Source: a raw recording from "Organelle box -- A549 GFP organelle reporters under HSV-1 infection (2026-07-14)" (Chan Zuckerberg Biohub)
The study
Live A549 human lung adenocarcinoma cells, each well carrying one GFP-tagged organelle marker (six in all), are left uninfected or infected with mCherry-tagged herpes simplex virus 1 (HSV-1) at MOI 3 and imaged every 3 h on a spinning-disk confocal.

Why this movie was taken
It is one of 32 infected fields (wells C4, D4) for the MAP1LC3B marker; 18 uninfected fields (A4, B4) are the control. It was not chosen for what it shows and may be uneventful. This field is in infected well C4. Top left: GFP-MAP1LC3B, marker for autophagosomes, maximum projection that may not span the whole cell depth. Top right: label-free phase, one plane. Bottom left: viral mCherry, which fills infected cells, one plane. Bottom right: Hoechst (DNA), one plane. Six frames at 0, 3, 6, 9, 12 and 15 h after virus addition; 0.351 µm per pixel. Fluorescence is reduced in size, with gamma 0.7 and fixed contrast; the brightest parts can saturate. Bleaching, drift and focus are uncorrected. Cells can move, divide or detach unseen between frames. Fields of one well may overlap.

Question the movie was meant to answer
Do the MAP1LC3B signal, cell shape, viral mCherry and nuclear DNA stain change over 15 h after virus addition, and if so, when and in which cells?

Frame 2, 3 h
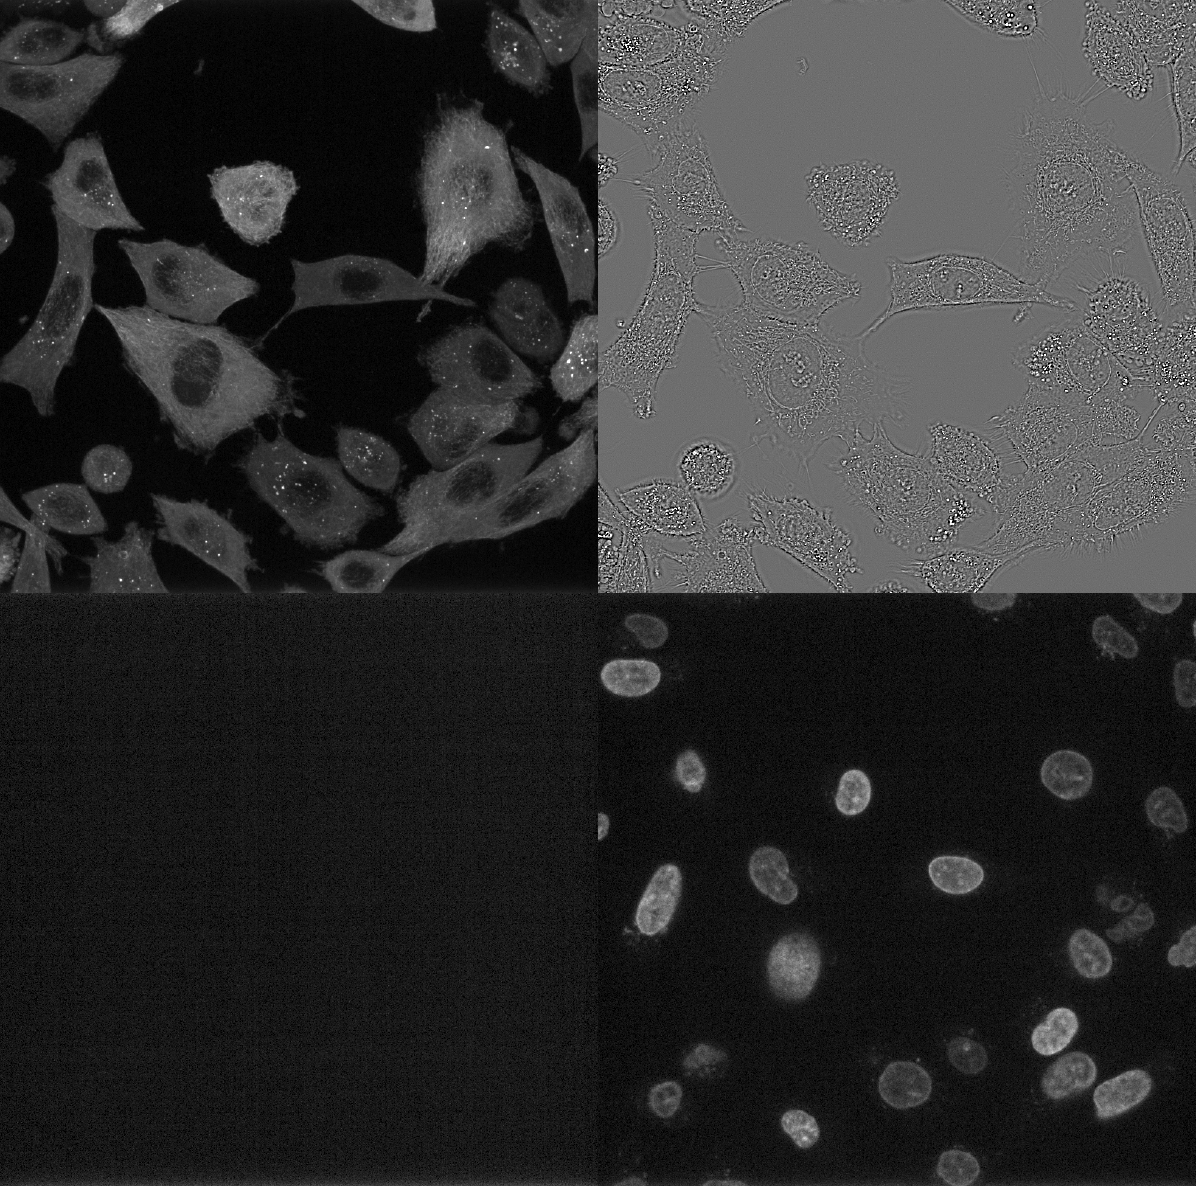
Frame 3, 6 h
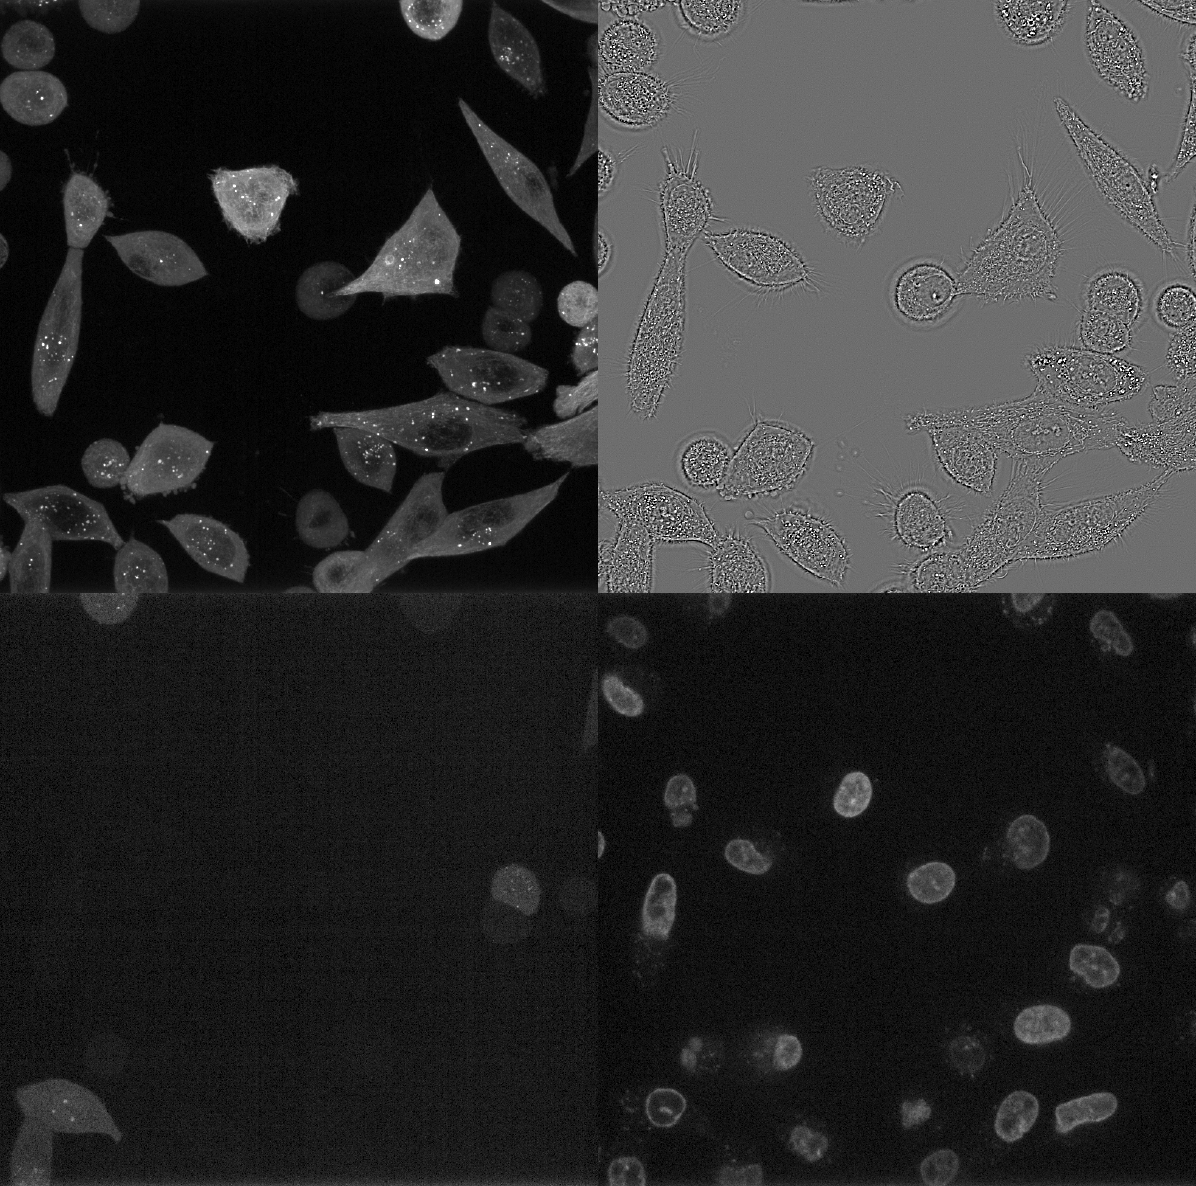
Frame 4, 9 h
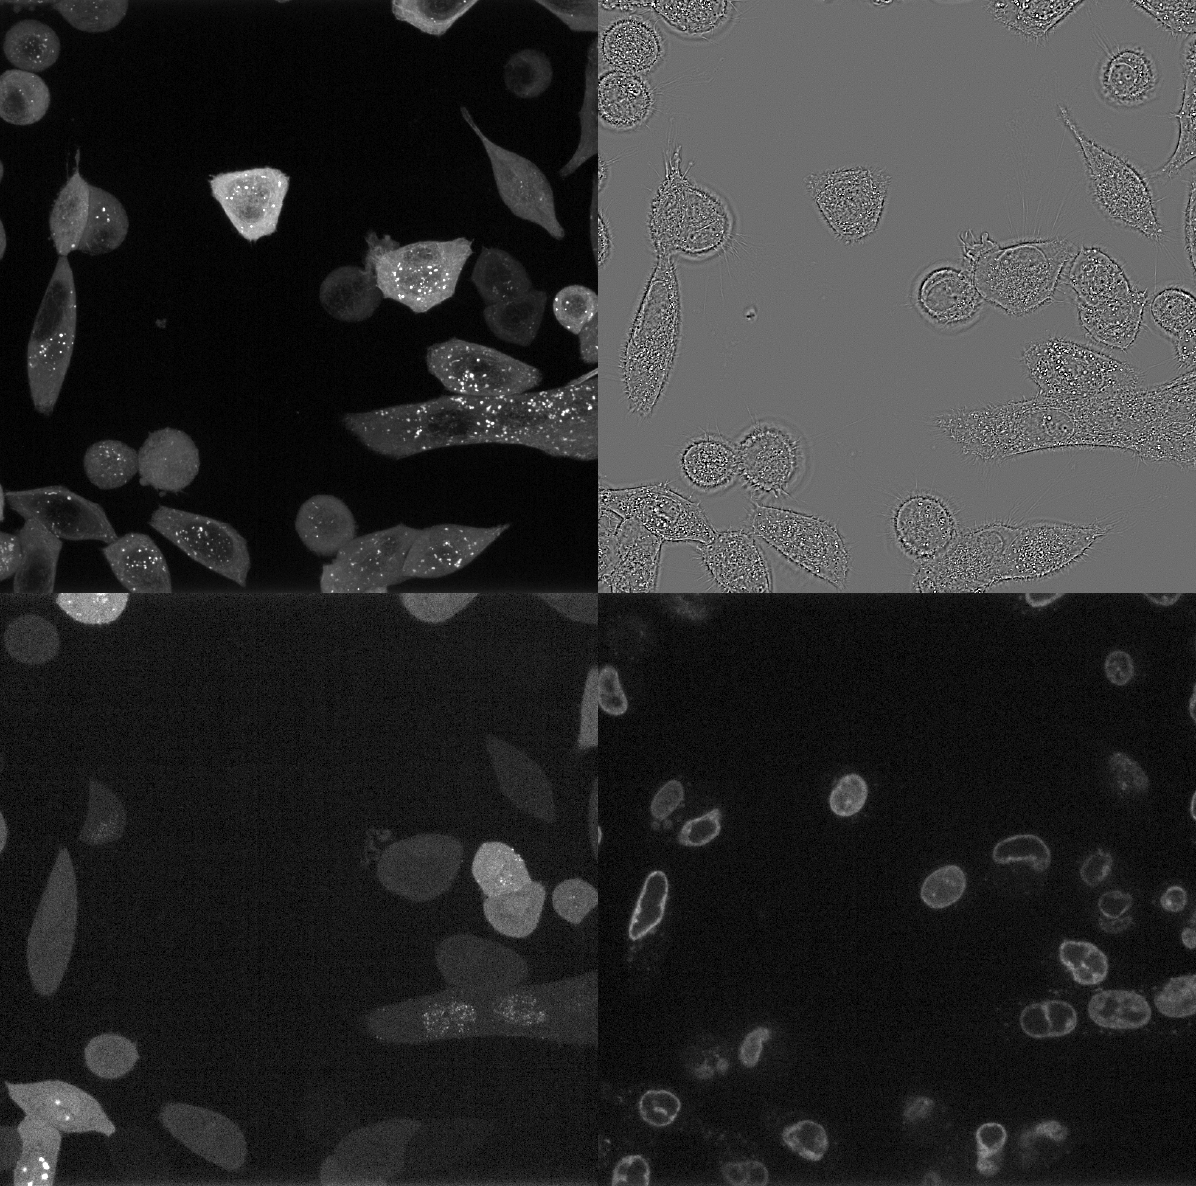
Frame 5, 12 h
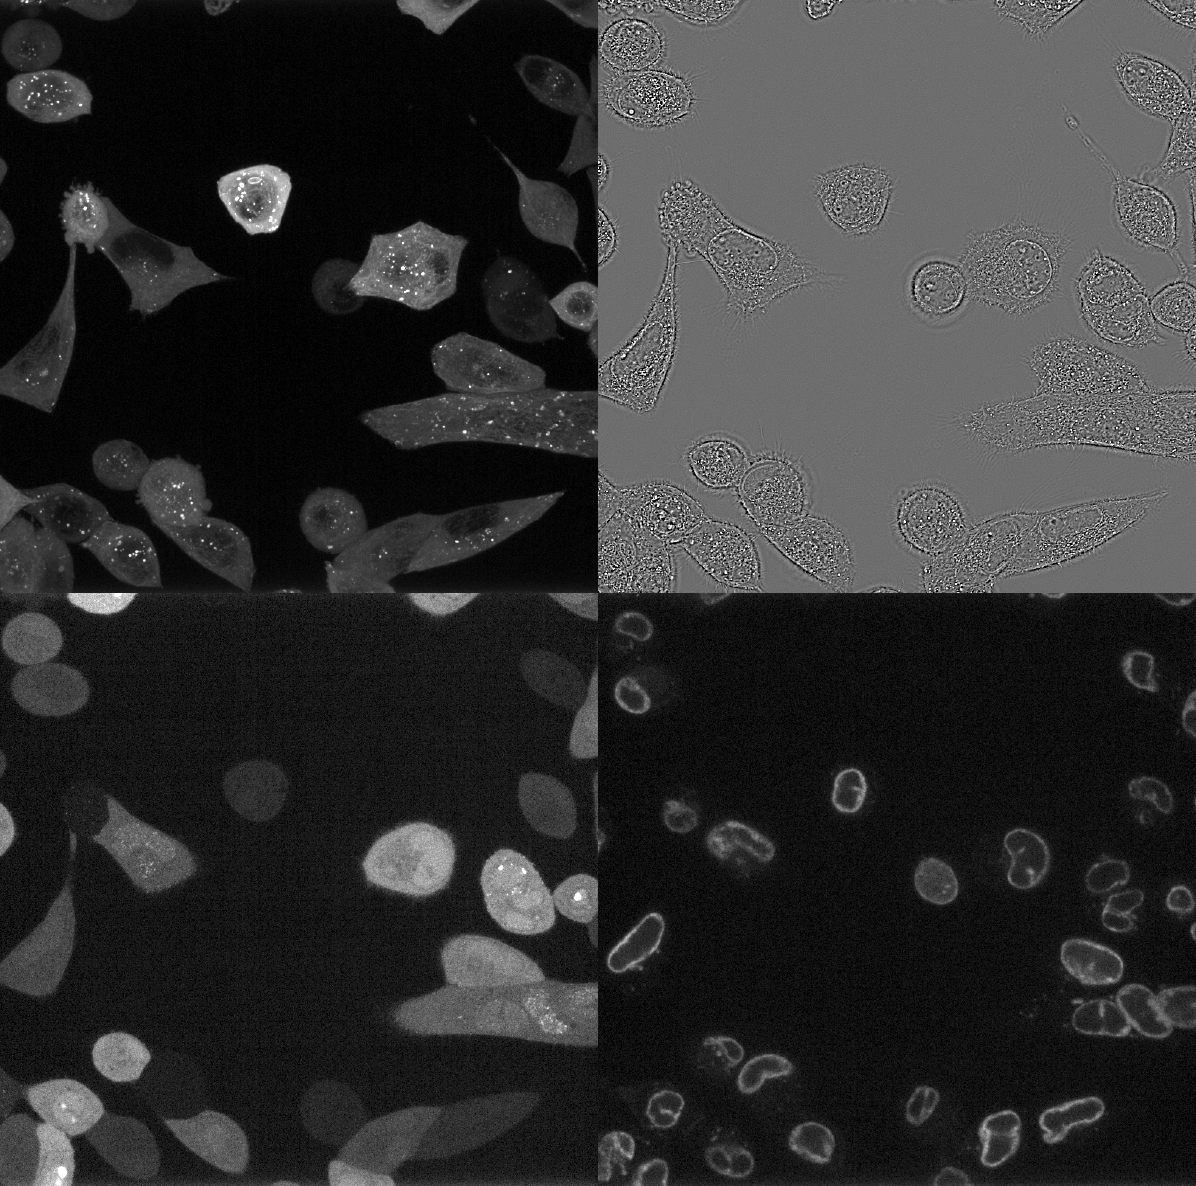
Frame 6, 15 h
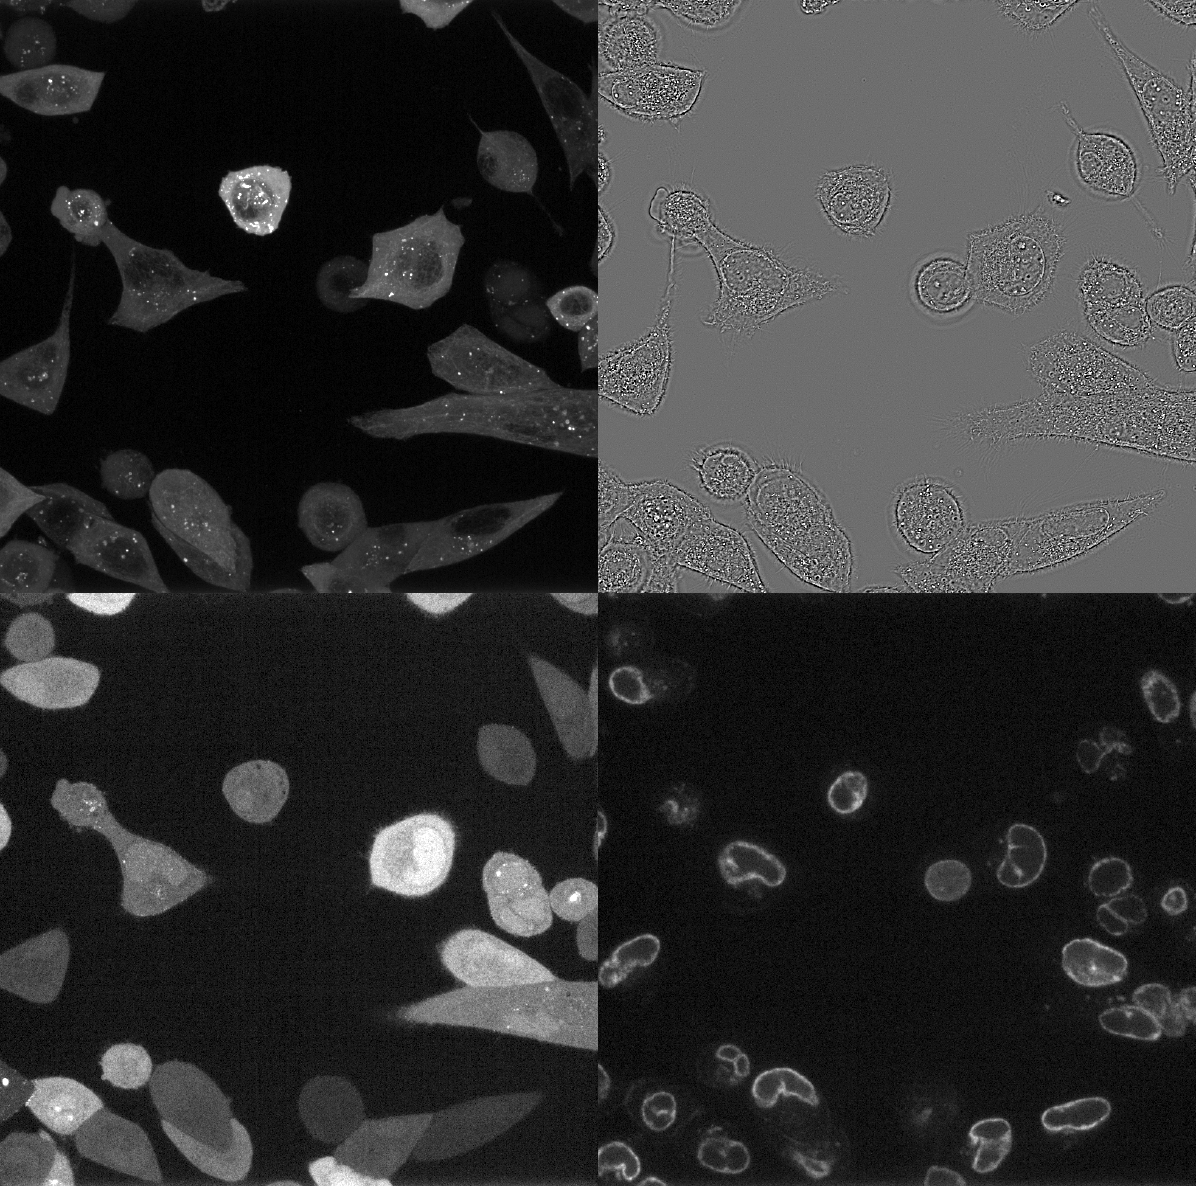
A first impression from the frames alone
A cell rounds and loses LC3 brightness together, yet never shows viral reporter and keeps evenly filled DNA. Seen: between 3 and 6 h the spindle cell becomes a smooth sphere. Its GFP-LC3 falls to a dim, nearly punctum-free level although rounding should thicken it and brighten a projection. It stays mCherry-negative to 15 h beside a bright neighbour, with a filled nucleus. Known: incoming HSV-1 tegument can shut off host protein synthesis, and abortive infections occur in other cells. Inference: it may be arrested after entry, have leaked cytosolic GFP while dying, or be resisting infection. Dim LC3 plus absent reporter would both follow from lost synthesis or a leaky membrane, which the earlier notes did not connect. The sphere could also extend outside the projected planes.

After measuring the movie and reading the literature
A rounded cell without detectable viral reporter
In a dish where nearly every cell lit up with herpes virus, one cell balled up early yet showed no clear viral glow and no viral-type DNA rearrangement by 15 hours; its infection was probably stalled or late, and its dimming was ordinary for these cells.

HSV-1 infection usually rounds A549 cells, fills them with reporter and pushes host DNA to the nuclear rim. One cell of 20 measured here rounds without clearly doing the other two. It is a spindle at 0 and 3 h and a sphere about 20 µm wide from 6 to 15 h. Its identity across 3-6 h is a likely link, not a proven one.

The tests that would establish the cause (viral genomes, immediate-early protein, nascent protein, viability, later frames, full z-stack) cannot be run on this movie. Stalled infection is therefore an inference.

The reporter is absent within error to 12 h. At 15 h two glare-matched measures give 1.2 and 1.8 units against a field median of 71.6, so a weak signal beside the saturated neighbour is not excluded. The Hoechst rim/core ratio stays at 1.00-1.09 while the field median reaches 1.5-1.6.

The first reader's LC3 claim did not survive. The target keeps 0.91 of its GFP across rounding and 0.64 from 6 to 15 h. The median linked cell keeps 0.63 over the latter interval in infected movies and 0.72 in uninfected ones. The dimming is ordinary, and a maximum projection cannot measure total protein or brighten simply with thickness. GFP exclusion from the nucleus is lost on rounding, which the projection could produce but a leak could too.

Across four infected movies, 9 of 117 nuclei were reporter-negative at 15 h; by eye only the target among them was a smooth dim sphere with an evenly filled nucleus. Two C4_0 nuclei negative at 15 h read 4.8 and 7.9 at 18 h, so delay is a serious rival. A blebbing C4_0 cell lost its GFP and stayed negative with a filled nucleus, so injury can look similar. Two D4_14 negative cells kept GFP and did not become spheres. Smooth round objects were found in no uninfected movie (0 of 2), by a crude census.

I favour an early infection that stalled or was delayed (about 62% together). Abortive and late-starting cells are established in PMC6570482. Rounding without detectable reporter is less expected from PMC10374626 and PMC10317221, but one cell, followed for 9 h after rounding, cannot establish an exception.

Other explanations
1. Early injury or partial leak, virus-triggered or not, about 22%. For: in C4_0 the cell at (170,423) blebs from 3 h, loses nearly all GFP, stays reporter-negative and keeps a filled nucleus; the target also loses GFP exclusion from the nucleus. Against: smooth edge, visible nucleoli, no condensed nucleus, GFP held near 12 from 9 to 15 h, and loss no greater than in ordinary cells.

2. Uninfected or resistant cell, rounded or detaching for an unrelated reason, about 11%. At MOI 3 the Poisson chance of no infectious unit is about 5%. For: 1 such cell in 20 is about that rate, and the reporter and DNA are as in uninfected cells. Against: no smooth round objects in two controls, and two D4_14 reporter-negative cells with filled nuclei, (448,165) and (499,152), did not become smooth spheres, though they partly retracted by 15 h.

3. Imaging or linking artefact, about 5%. mCherry and Hoechst are single slices; a sharp nucleus argues against missed mCherry only if both share a plane, which is assumed. The 3-6 h identity could be wrong, which would remove the spindle-to-sphere story but not the round negative cell. The GFP level could be changed by a 20 µm sphere leaving the projected depth.

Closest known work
PMC6570482 (opened), nearest: fibroblasts at MOI 2 with ICP4-YFP; 45% of 1,814 exposed cells were ICP4-negative at 5 h and judged abortively infected, and timing of onset varied widely. Same: reporter-negative cells among positives, delayed onset. Differs: cell type and reporter; the passages read do not describe rounding.

PMC6070287 (opened): cells with undetectable or very low ICP4 had translation at 5-15% of uninfected cells during HSV spread. Makes shutoff without detectable viral protein possible; not measured here.

PMC10374626 (opened): HeLa cells; abortive low-expression class described, but smaller, rounder cells had higher viral expression.

PMC10317221 (opened): rounding was absent with a VP22-null virus that shuts off late translation, so rounding without reporter is less expected; fibroblasts.

PMC5378911 and PMC6832731 (abstracts only): chromatin marginalization accompanies replication compartments.

What is left as new: one A549 cell that is round and reporter-negative for 9 h with filled DNA.

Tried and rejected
Local nuclear mCherry at 15 h first read 7.0, contaminated by the saturated neighbour; glare-matched values are 1.2 and 1.8. My first comparison of target GFP with the field's median foreground (7% fall, 3-12 h) made the loss look special; following linked nuclei removed that. The object census crashed on a confluent field and was rerun with looser rules; it undercounts and confluent controls are segmented poorly, so its zero is weak evidence. Area-summed GFP (75% fall, 3-9 h) is not a protein measure in a maximum projection. Dimness is not specific: reporter-positive round cells at 10-16 units exist. Rim/core below 0.8 comes mostly from blurred nuclei, so I did not count 'filled' nuclei automatically.

